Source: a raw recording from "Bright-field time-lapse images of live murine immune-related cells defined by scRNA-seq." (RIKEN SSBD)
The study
Single live mouse cells were filmed in bright field, then isolated by an automated cell picker and profiled by single-cell RNA sequencing, which gave each cell its type. One set covers three cell lines (T cell, leukemia, hematopoietic progenitor); the other covers primary blood CD4+ T, CD8+ T and B cells.

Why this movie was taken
It is one of many recordings in a collection that pairs the label-free appearance of a live cell with its sequencing-defined type. This cell was typed as the T cell line; the three lines were apparently imaged as a mixture (inferred from the file name). Greyscale transmitted light, Nikon Ti2-E inverted microscope, 20x objective, one focal plane, no fluorescent marker; brightness is optical contrast and depends on focus. 30 frames, 1 min apart, 0 to 29 min. The field is a 32 x 32 µm crop, enlarged 4x to 0.08 µm per pixel, with fixed contrast. The crop appears to be re-centred on the cell in each frame, so travel across the dish cannot be read. No treatment or control is recorded; medium, temperature and substrate are unknown.

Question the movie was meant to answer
What do the outline, size and internal texture of this live cell look like, and do they change over 29 min?

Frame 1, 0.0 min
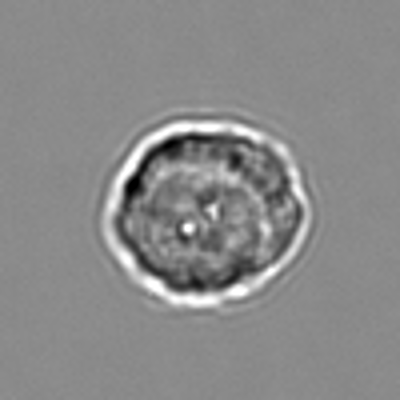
This is a single mouse T cell line cell, living as a suspension cell and kept in shape by a thin actin–myosin cortex under the plasma membrane. In lymphoid lines like this one, a large nucleus usually fills most of the cell. The remaining cytoplasm carries mitochondria, vesicles and lipid droplets, and cortical tension competes with actin-driven protrusion to set the outline. With no label and no stimulus recorded, the movie probes how much this living cell's shape and internal texture vary by themselves over half an hour, for pairing with its sequenced identity.

At the start the cell is rounded and apparently intact, about 15–16 µm across including its refractile edge, which is large compared with a resting blood lymphocyte and fits a growing line. Its cortex is not perfectly smooth: shallow scallops and a blunt corner on one flank suggest small ruffles or local slackness, but no uropod or long protrusion is seen. A curved boundary enclosing smoother material is probably the nuclear envelope, with granular cytoplasm thicker on the side next to the blunt corner. Two compact, highly refractile bodies near the centre could be lipid droplets or vesicles lying over the nucleus, or nucleoli; one focal plane cannot decide. Nothing indicates division or death.

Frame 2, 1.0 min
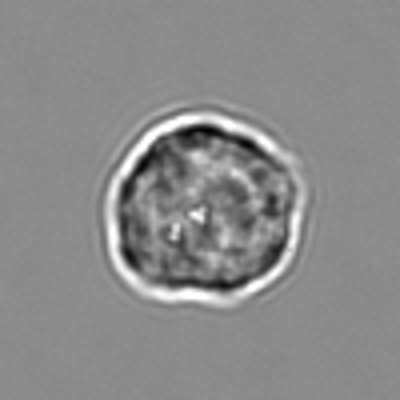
The cell is remodelling its cortex within a minute while keeping its size, which suggests local shifts in actin–myosin tension rather than swelling or directed polarisation. The blunt corner has drawn in and the outline is nearly as tall as it is wide, about 15–16 µm. A smaller shoulder now sits further round the same flank, and the opposite margin has a shallow dent. No protrusion has been extended.

Inside, the two refractile bodies have moved together about 1 µm away from that flank relative to the outline, still roughly 2.3 µm apart. This fits both lying in or on one structure, probably the nucleus or the cytoplasm beside it, that shifted or rolled as a unit. One has changed from round to short and rod-like, perhaps a tilted body or two close granules. The probable nuclear boundary is clear only as a short arc and the interior looks more mottled; a small roll or focus change could explain this without real reorganisation.

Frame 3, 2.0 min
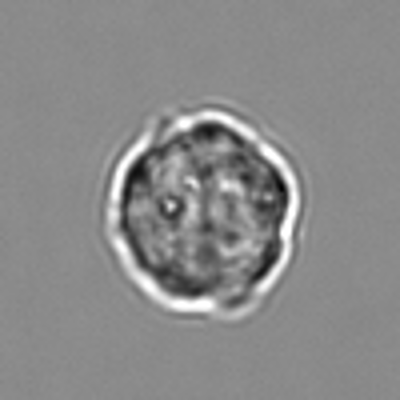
The cell is now pushing out its cortex in small local patches, the first sign of protrusive activity. Two thin, low-contrast lips break the otherwise continuous refractile edge at nearly opposite points, the larger about 2–3 µm wide. They are probably actin-driven ruffles or shallow blebs where membrane has lifted from the cortex; bright field cannot separate these. Meanwhile the earlier shoulder and dent have smoothed and a new notch has formed on another flank, so the cortex is turning over within a minute at several sites, without a single front. The cell is slightly elongated, about 15 by 16.5 µm, with no clear size change.

The two refractile bodies have moved together again, by roughly 2–3 µm, staying about 2.4 µm apart. One is now a compact spot with a dark surround and the other a fainter crescent, so they probably sit at different depths. This strengthens the case for a roll of the cell or its interior, and weakens any reading of independent vesicle transport.

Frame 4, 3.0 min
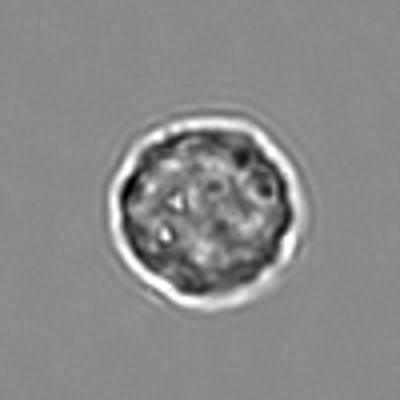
The cell has pulled in both lips and rounded up, now about 15.5 µm in each direction. Its protrusions therefore last no more than a couple of minutes, and cortical tension currently has the upper hand. The refractile edge is continuous again where one lip stood; only a soft, low-contrast rim persists near the other. Shallow scallops and a blunt corner remain. With the long axis shortened and no obvious widening, the cell probably changed shape or tilted rather than lost volume.

The two refractile bodies have swung back together by about 2 µm, undoing much of the move of the previous minute, and the line joining them has turned by roughly 20° as their spacing widened slightly to about 2.8 µm. A shared out-and-back movement fits the cell, or its nucleus with nearby cytoplasm, rocking and rotating rather than rolling steadily one way; bright field cannot separate these. Two compact dark bodies, each about 1 µm across, now stand out under the opposite margin. They are probably vesicles or granules brought to a different depth by that rocking, though new vesicle formation cannot be excluded.

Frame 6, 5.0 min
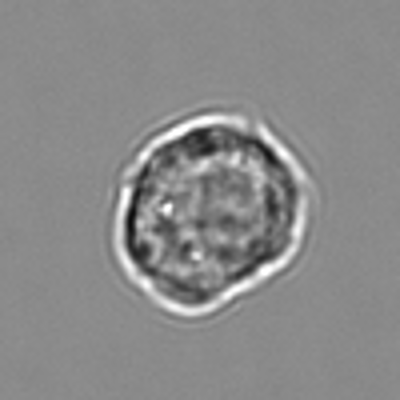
The cell has resumed pushing and pulling at its cortex, and now at several sites together. Its outline turned polygonal, then drew out into a broad, blunt bulge beside a flattened, slightly indented flank, leaving it about 15.5 by 16.5 µm. The refractile edge is interrupted at three points, with a thin lip at one, fitting small ruffles or shallow blebs. Uneven actin–myosin tension probably drives this; a bulge in one frame is not yet a stable front.

At 4 min the two refractile bodies only faded: faint granules lay about 1 µm from their places while the surrounding texture barely changed, so they probably left focus. By 5 min two sharp ones lay about 4.5 µm apart. The line joining them turned by about 25° in each minute, some 50° in all, so they are probably the same pair. In the last minute one moved about 2 µm and the other only about 0.5 µm, so tilt or local movement must add to any plain rotation. The dark bodies under the margin have gone, probably out of focus. A smoother, off-centre zone bounded by granules is probably the nucleus; both bright bodies lie at or outside its edge, favouring droplets or vesicles over nucleoli.

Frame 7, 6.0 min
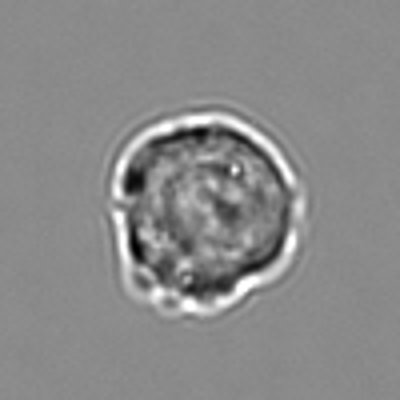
The cell has concentrated its protrusive activity at one flank, beside the blunt bulge, where two small lobes of about 1–2 µm now lie side by side. Each has a greyer, granule-poor interior, and a refractile line separates the larger from the granular cell body. That fits shallow blebs, where pressure lifts membrane off a weakened cortex, although a folded ruffle could look similar. The adjoining indentation has sharpened while the far side has rounded into a smooth arc, so the cortex is now uneven from one side to the other. Overall size is steady at about 15.5 by 16.5 µm, which argues against swelling.

The two brightest bodies are now about 9.5 µm apart, too far to be assumed the earlier pair. One probably matches a fainter granule already near the nuclear edge; the other, now ring-like, may have moved about 2 µm toward the bulge. My coordinated-roll reading therefore cannot be extended here. A central dark patch could be a nucleolus.

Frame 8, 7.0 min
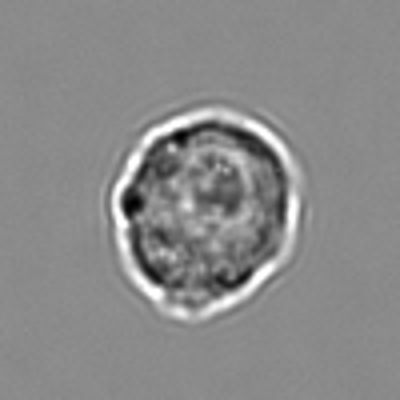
The cell has taken back both small lobes within a minute and restored a nearly continuous refractile edge, so cortical contraction again outpaces protrusion. Such quick removal fits bleb retraction, in which actin and myosin reassemble under the lifted membrane, though a collapsing ruffle remains possible. The neighbouring indentation has flattened and the notch on the adjacent flank has shallowed. The cell now tapers to a blunt tip beside the former lobes, with mottled cytoplasm reaching toward the edge there. At about 15 by 17 µm, it has elongated slightly without clear swelling, and the tip is not yet a stable front.

The contents have mostly turned. A dark body under the margin and the notch beside it moved the same way round the rim by about 10–15°, and the interior texture matches the previous minute best after a similar turn. Surface and contents therefore probably rotated together, with some tilt. A faint doublet within about 1.5 µm of the brighter body's last position may be that body out of focus. A curved boundary has become clear around an off-centre zone about 5–6 µm wide that holds a broader dark patch. It could be part of the nuclear envelope or a nuclear fold, with nucleolar material inside; it looks small for a whole lymphoblast nucleus.

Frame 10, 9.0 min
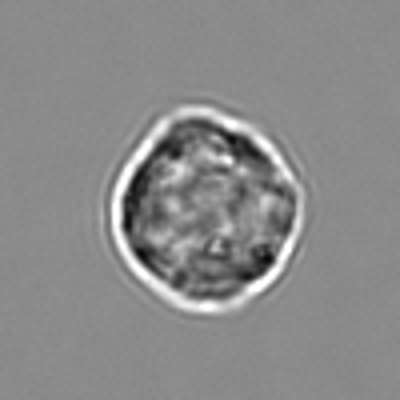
The cell has given up the blunt tip it had at 7 min and reshaped its cortex again, so that tip was not a leading edge. By 8 min the tip had flattened into a shallow indentation and the cell had shortened to about 15.5 by 16 µm. A minute later that flank bulged smoothly outward, while a blunt corner formed at the opposite pole and a smaller one on an adjoining side. At about 15.5 by 16.5 µm there is no clear swelling; contraction probably relaxes at one site as it tightens at another, although a roll could also bring new contours into view.

At 8 min a bright arc partly bordered a smoother interior zone roughly 9 µm wide, more plausible for this cell's nucleus than the 5–6 µm zone I outlined earlier; by 9 min the arc had broken into patches. One triangular refractile body, probably a droplet or vesicle, persisted through the last minute. It and a nearby dark granule each shifted a little over 1 µm, and the interior texture turned the same way by about 15°, so a small turn of the whole interior explains this better than transport of one vesicle.

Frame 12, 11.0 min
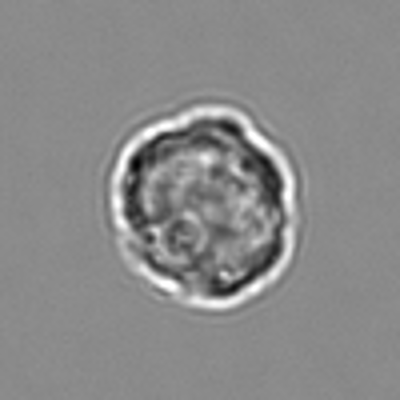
The cell tightens and then loosens its cortex again, still without choosing a front. By 10 min the bulge and corners of 9 min had mostly drawn in, leaving it about 16 µm across with short edge gaps on one side. By 11 min those gaps had closed, while a rounded lobe flanked by shallow indentations formed at one pole. A thin, grey double-edged lip now runs about 4 µm along another flank, the broadest lip so far. It is probably a ruffle or shallow bleb, sited apart from the gaps just closed. At about 15 by 16.5 µm, size is unchanged.

A dark granule near the lip turned back about 10° by 10 min, then another 25–30°, or just over 2 µm, by 11 min, so the interior rocks rather than rolling one way. The triangular refractile body blurred at 10 min. At 11 min a ring about 3–3.5 µm wide with a darker, textured centre lies about where that body would be had it turned with the granule, and at the same distance from it, about 3 µm. The ring is therefore most simply a defocused droplet or vesicle. A vacuole or macropinosome, for which no uptake was seen, a nucleolus or a folded nuclear edge remains possible.

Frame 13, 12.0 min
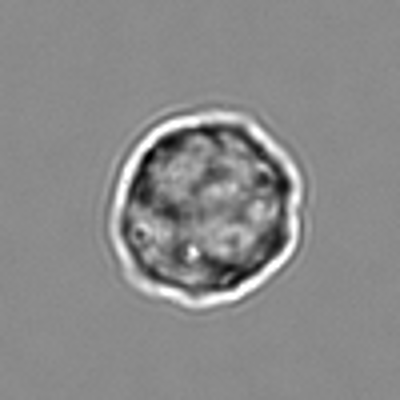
The cell has reversed most of its last round of protrusion within a minute, drawing in the lobe at one pole and most of the broad lip, so even the widest lip so far was short-lived. The refractile edge has recovered along much of the lip's length, leaving a faint stretch of about 1–1.5 µm, and the cell has rounded to about 15.5 µm each way. Cortical contraction probably did this, whether the lip was a ruffle or a bleb. Meanwhile, a small notch between two blunt corners has formed on another flank: local tension has shifted rather than the whole cortex becoming smooth.

Inside, the 3–3.5 µm ring has vanished, and a compact refractile body now lies within 2 µm of its former centre. No collapse or fusion was seen; the ring may have been this body out of focus, which weakens but does not exclude a vacuole or macropinosome. The dark granule beside it probably persists, shifted about 1 µm, which argues against a large turn in the image plane. Most other texture cannot be matched with that of 11 min, so a tilt probably brought a different section into focus. The nuclear boundary cannot be traced.

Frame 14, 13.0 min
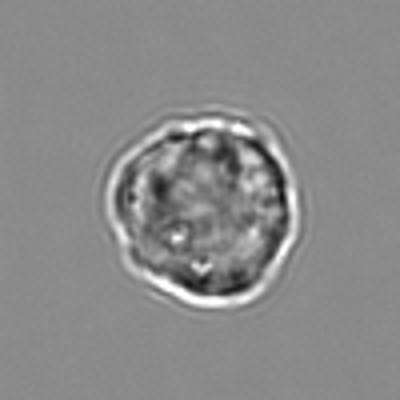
The cell's interior has turned as a unit while its cortex kept reshaping, most simply explained by the whole cell rotating with a slight tilt. Three probable landmarks, the refractile body, the dark granule under the margin and a diffuse dark patch, moved about 1.5–3 µm, all swinging the same way around the cell centre by roughly 25–30°. Independent vesicle transport would rarely produce such agreement, although rotation of the nucleus and its surrounding cytoplasm within the cortex remains possible. A new V-shaped refractile body near the margin was probably brought into focus by the tilt.

The notch has closed, while another flank has flattened beside a new corner. The refractile edge has faded or broken nearby, with a faint outer rim, perhaps a low ruffle, shallow bleb or tilted edge. Overall size stays near 15–15.5 µm, so swelling is unlikely. A smoother central zone about 6–7 µm wide, bordered by granules, is probably part of the nucleus.

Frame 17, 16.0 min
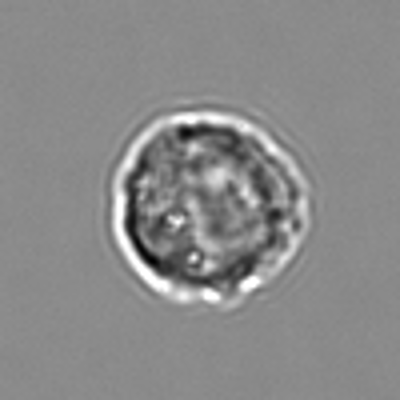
The cell's contents have again turned together, now in a single step, while its cortex keeps changing shape. The two refractile bodies can be followed throughout, staying about 3–3.5 µm apart. They barely circled the cell centre until 15 min, then swung roughly 25–35° in the last minute. Dark granules on the opposite flank probably shifted the same way, so whole-cell rotation with some tilt remains simplest, though the interior could be turning inside the cortex. The V-shaped body became rod-like, then a compact spot, as expected if its orientation or depth changed.

The cortex flattened to about 16 by 14.5 µm, became polygonal, and rounded to 15.5 µm, with no clear swelling. A new notch now breaks the edge beside a small lip, and granules approach a thinner rim on the neighbouring flank, fitting local ruffling or blebbing, or tilt.

An arc borders a smoother zone 6–7 µm across, probably part of the nucleus. Both bodies lie outside it, favouring cytoplasmic droplets or vesicles.

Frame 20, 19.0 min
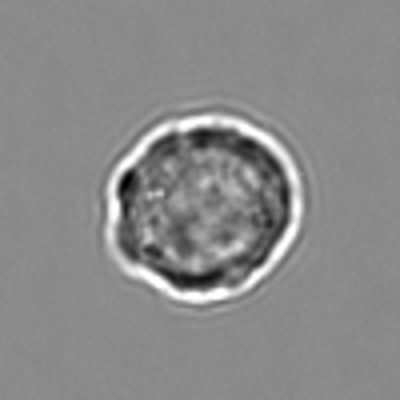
The cell has held its contents in place for two minutes and then changed their whole aspect in one, so the interior again seems to turn in steps. Both refractile bodies kept nearly the same positions from 16 to 18 min; one faded at 17 min and returned, so fading alone need not mean a droplet or vesicle was lost. By 19 min both had gone. A small bright doublet and a dark granule under one flank, about 4.5 µm apart, could be the same pair after a 40° roll and depth change, but I cannot confirm it. Ring-like bodies seen at 18 min also vanished, probably by defocus.

The cortex closed its notch, became polygonal, then sharpened one corner and flattened the adjoining side. That corner has now rounded off, while two shallow lobes separated by an indentation occupy the opposite flank, probably local bulging. Size holds near 15.5 µm.

A finely granular central zone, 8–10 µm wide, is probably more of the nucleus than the 6–7 µm outlined earlier.

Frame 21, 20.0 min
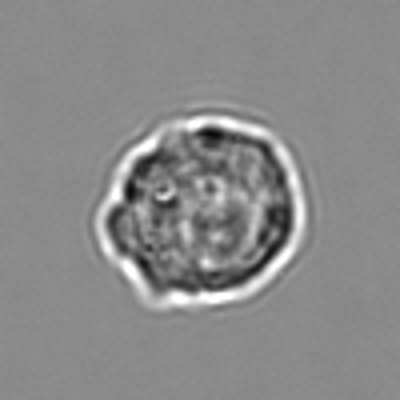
The cell has enlarged one of the two lobes it formed by 19 min instead of retracting it. The lobe now spans about 4 µm of the flank and stands out 1.5–2 µm, with a sharp notch on one side and a darker line separating its greyer, granule-poor interior from the cell body. That fits a bleb filling where membrane has lifted from a weakened cortex, though a folded ruffle remains possible. The neighbouring lobe has flattened, while a small pointed corner and a 2 µm edge gap with a grey patch have appeared elsewhere, so the weakness is not confined to one front. The lobe accounts for much of the lengthening to about 17 by 15.5 µm; swelling is not needed.

Inside, little has turned. The bright doublet has probably become a crescent-edged ring about 1.5 µm wide, only 0.5–1 µm away, and a small central dark spot stayed put. This favours a slight depth change of one droplet or vesicle. A clearer arc beside the far margin is probably part of the nuclear edge.

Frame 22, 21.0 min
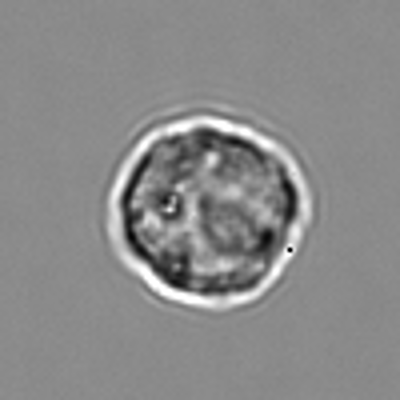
The cell has pulled its lobe back in within a minute of enlarging it, so even its most prominent bulge did not become a leading edge. This speed fits a bleb whose actin–myosin cortex re-formed beneath the membrane and contracted, although a collapsing ruffle is still possible. The pointed corner has also smoothed and the edge gap has closed, leaving a rounder cell of about 16 by 15.5 µm with no clear volume change. A blunt corner with a thicker, fainter rim now marks the opposite flank, perhaps a new local bulge or a tilted edge.

The ring-like refractile body has persisted with its crescent reshaped, shifting only about 1 µm, and a dark body near the far margin lies almost where a thinner one was. This favours slight tilt or depth change over a large roll. The nuclear arc has faded, while an oval dark-bordered zone about 4–5 µm wide is now visible, possibly a nuclear fold or nucleolar region rather than the whole nucleus.

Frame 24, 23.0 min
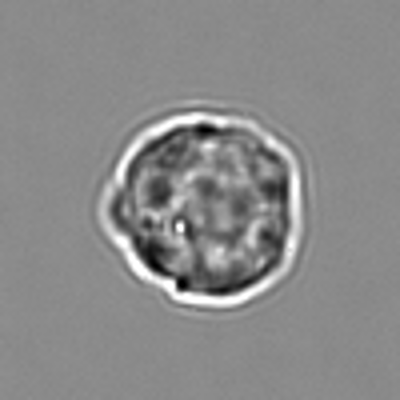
The cell has pushed out a lobe again, about two minutes after withdrawing the last one and on the same flank as seen in the field. At 22 min the refractile edge weakened there, on the flank nearest the bright body; by 23 min membrane bulged about 1–1.5 µm over a 4–5 µm base. A dark inner line still separates its grey interior from the granular cytoplasm. This order fits local cortical weakening before a bleb fills, although a ruffle remains possible. The bright body has turned about 40° round the cell centre since 21 min, so if the surface turned with it, a different patch of cortex has bulged; if not, one patch weakened twice. The opposite flank has straightened, and overall size stays near 16 by 15.5 µm, against swelling.

Inside, the bright body persists, changing from V-shaped to a compact spot. Between 22 and 23 min it, a dark patch about 2 µm wide and a granule under the margin probably swung the same way around the cell centre, by unequal angles of about 10–30°. This fits partial rotation with tilt, perhaps with local cytoplasmic movement. The dark patch could be a nucleolus or a defocused vacuole. The central oval zone is now indistinct.

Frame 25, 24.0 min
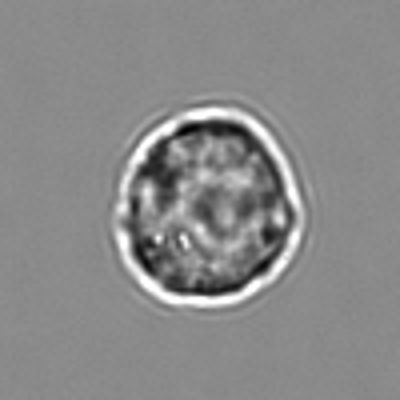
The cell has taken back its latest lobe within a minute, probably by rebuilding and contracting actin–myosin beneath the lifted membrane, as expected for a bleb, though a ruffle could also collapse this fast. Only a narrow break in the refractile edge marks the site. The straight flank opposite has become a blunt corner, and the small step where the marginal granule lay has smoothed. At about 15 by 16 µm, the cell shows a change of shape without clear swelling or shrinkage, and still no stable front.

The swing I inferred at 23 min has slowed. The bright body, now rod-like, moved only about 1 µm further the same way, roughly 10–15° round the cell centre, while the dark patch stayed nearly in place but became less distinct. A second refractile spot 2 µm from the bright body was probably brought into focus by slight tilt or local cytoplasmic movement. A clearer arc now partly borders a zone about 6 µm wide with two dark patches, possibly part of the nucleus with nucleoli.

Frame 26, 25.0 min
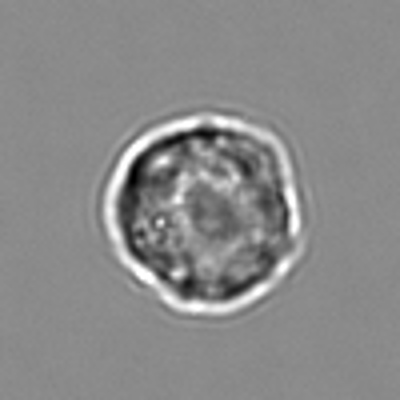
The cell has closed the last edge break and loosened its cortex elsewhere, so protrusion again changes site within a minute rather than building a front. The refractile edge is continuous where the previous lobe was withdrawn. A 1–2 µm gap with a small grey lip now lies close to the earlier blunt corner, fitting a shallow bleb or ruffle. Another flank has straightened beside a new corner, and a shallow dent has formed on the opposite side. At about 16 µm each way, the cell shows no clear swelling.

The interior has turned back. One sharp, dark-ringed spot replaces the bright pair; it could be either body, displaced roughly 1.5–2.5 µm, and the other has probably left focus. Whichever it is, it moved against the swing of 22–24 min, by about 20–40° round the cell centre, which fits rocking rather than steady rolling. The two central dark patches have given way to one smoother grey area about 4–5 µm across, bordered on one side by bright granules. Roll or tilt probably explains this, and it makes my reading of the patches as separate nucleoli less secure. The grey area may be part of the nucleus.

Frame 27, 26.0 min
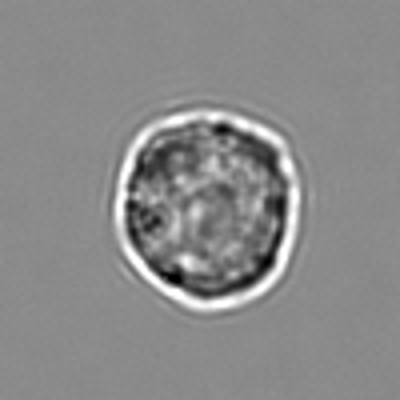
The cell has tightened its cortex all the way round, withdrawing the small grey lip and filling out the shallow dent within a minute, so this protrusion too failed to become a front. The refractile edge is now continuous, with only blunt corners left, and no replacement lobe is visible. The cell is about 15 by 16 µm, narrower in one direction; a shape change or slight tilt explains this without volume loss.

The interior has kept its broad layout. The sharp bright spot has gone, but a cluster of dark granules about 2 µm wide sits within 1 µm of its place, where smaller dark specks already lay. These are probably the same droplets or vesicles at another depth, since defocus can turn such bodies from bright to dark. A bright patch near the margin shifted only about 1 µm, arguing against a large roll. The central smooth area now appears as an oval 3–4 µm wide with a darker upper border and a bright streak, perhaps a nucleolus or nuclear fold rather than the whole nucleus.

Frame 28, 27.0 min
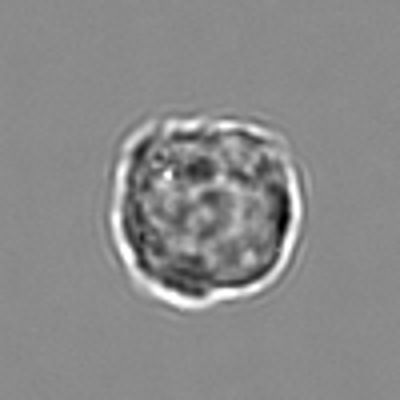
The cell has loosened its cortex again only a minute after tightening it all round, so the smooth state at 26 min was a pause between bouts of activity. One flank has flattened and its refractile edge is broken by a gap of about 1 µm, with a fainter, wider rim at the neighbouring corner. A shallow notch has also formed on the opposite flank. Patchy weakening of actin–myosin tension, with small ruffles or early blebs, probably explains this, although a tilted edge could fade similarly. The cell is about 15 µm each way, without clear swelling.

Inside, the pattern has changed about as strongly as in any minute, and most of it cannot be matched with that of 26 min even after turning. The dark granule cluster and the bright marginal patch are lost from their places, while a sharp refractile spot, probably a droplet or vesicle, has appeared close to where a fainter one lay; it could instead be part of the lost cluster carried about 4 µm. A roll that brought a new section into focus is therefore likelier than a slight tilt. The central oval nevertheless lies nearly where it was, with a patchier interior and a clearer curved border, so a nucleolus or nuclear fold that held its place remains plausible.

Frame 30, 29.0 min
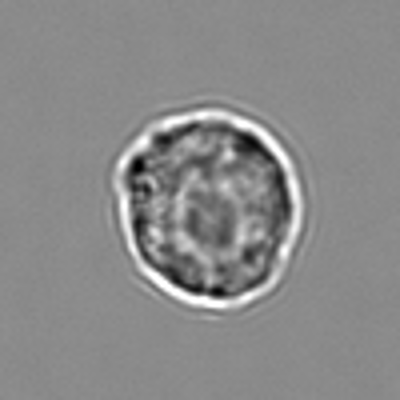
The cell ends the movie as it began, rounded and unpolarised, after one more short-lived protrusion. By 28 min it had closed the earlier edge gap and pushed out a broad lobe over about 5 µm of one flank, its greyer, granule-poor interior set off by a darker inner line, as in a bleb. A minute later only a blunt corner remained. Two neighbouring granules, 1.8–1.9 µm apart, had moved together about 2–2.5 µm to the margin there. Most of that move was a swing of roughly 20–25° round the cell centre, with only about 1 µm outward, so a partial rotation explains it at least as well as granular cytoplasm entering the collapsing lobe.

The central smoother zone stayed near its place and now shows as an oval 4–5 µm wide with a brighter border, so a nuclear fold or large nucleolus remains plausible, though the whole nuclear outline is still uncertain.

Over 29 min the cell changed outline and visible texture almost every minute, yet stayed about 15–17 µm across, with no division, death or lasting front. This suggests a continually remodelled cortex around a fairly constant volume.

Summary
This T cell line cell behaves as a suspension lymphoid cell whose outline is probably set by cortical actin–myosin tension working against internal pressure and actin-driven protrusion. It began rounded with a blunt corner (0 min), then repeatedly loosened its cortex at one site and tightened it again. Small lips came at 2 min, paired lobes at 6 min, a broad lip at 11 min, and grey, granule-poor lobes at 20, 23 and 28 min. Most were withdrawn within a minute, a speed that fits T cell blebs, which in Arp3-depleted T cells retract in about half a minute (PMC7028084), though ruffles remain possible. Protrusions arose on several flanks, with those at 20 and 23 min on the same side of the field, and none became a lasting front.

The contents rocked rather than rolling steadily. Landmarks swung out and back at 1–3 min, turned together by about 15° at 6–7 and 8–9 min, turned the other way at 12–13 and 15–16 min, and stayed nearly in place at 16–18 min. A bright body then drifted back at 20–24 min and reversed at 25 min. Refractile droplets or vesicles faded and reappeared, probably with depth. By 29 min the cell was rounded and unpolarised again, without visible division or death.

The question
The movie answers the question partly. Outline and size are clear: the cell is rounded to slightly polygonal, stays about 15–17 µm across (0, 13 and 29 min) with a projected area varying only about 10%, and changes its contour almost every minute through small, reversible lobes (6, 20–21, 23–24 and 28–29 min). One plane gives width, not volume, so constant volume is only inferred.

Texture is less clear. The cytoplasm is granular with a few refractile bodies around a smoother, probably nuclear zone, and the pattern changes strongly between many frames. Tilt and focus cannot be separated from real reorganisation, and the nuclear outline stays uncertain. Two other cells of this line, filmed the same way, were also rounded, whereas one leukemia line cell was elongated with a tail-like process; so few cells cannot show which features distinguish T cells.

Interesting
1. The cell makes brief lobes at several sites. This could be spontaneous blebbing from patchy cortical weakness, perhaps because adhesion or a polarity cue is lacking. Because the contents and perhaps the surface turn, lobes on one flank need not come from one patch of cortex. I am fairly confident of the turnover, and moderately of blebs over ruffles. Second-scale imaging of membrane and F-actin reporters would test it: ROCK inhibition should suppress blebs, while lowering Arp2/3 activity should remove ruffles but favour blebs, as Arp3 depletion does in T cells (PMC7028084).

2. The interior seems to turn in steps separated by pauses, and the steps reverse. At 6–7 min a surface notch turned with the contents, which suggests the whole cell rocks, perhaps nudged by lobe retraction or by the medium; at other times the nucleus might turn within the cortex. Confidence is low to moderate, because landmarks were often lost. Fast 3D imaging of labelled nucleus, organelles and surface beads would separate these.

3. A ring 3–3.5 µm wide at 11 min lay about where a refractile body would have been carried, and was gone a minute later. It is most simply that droplet or vesicle out of focus, but a short-lived macropinosome would look similar. Confidence is moderate. A focal series with a fluid-phase tracer and a lipid droplet dye would decide.

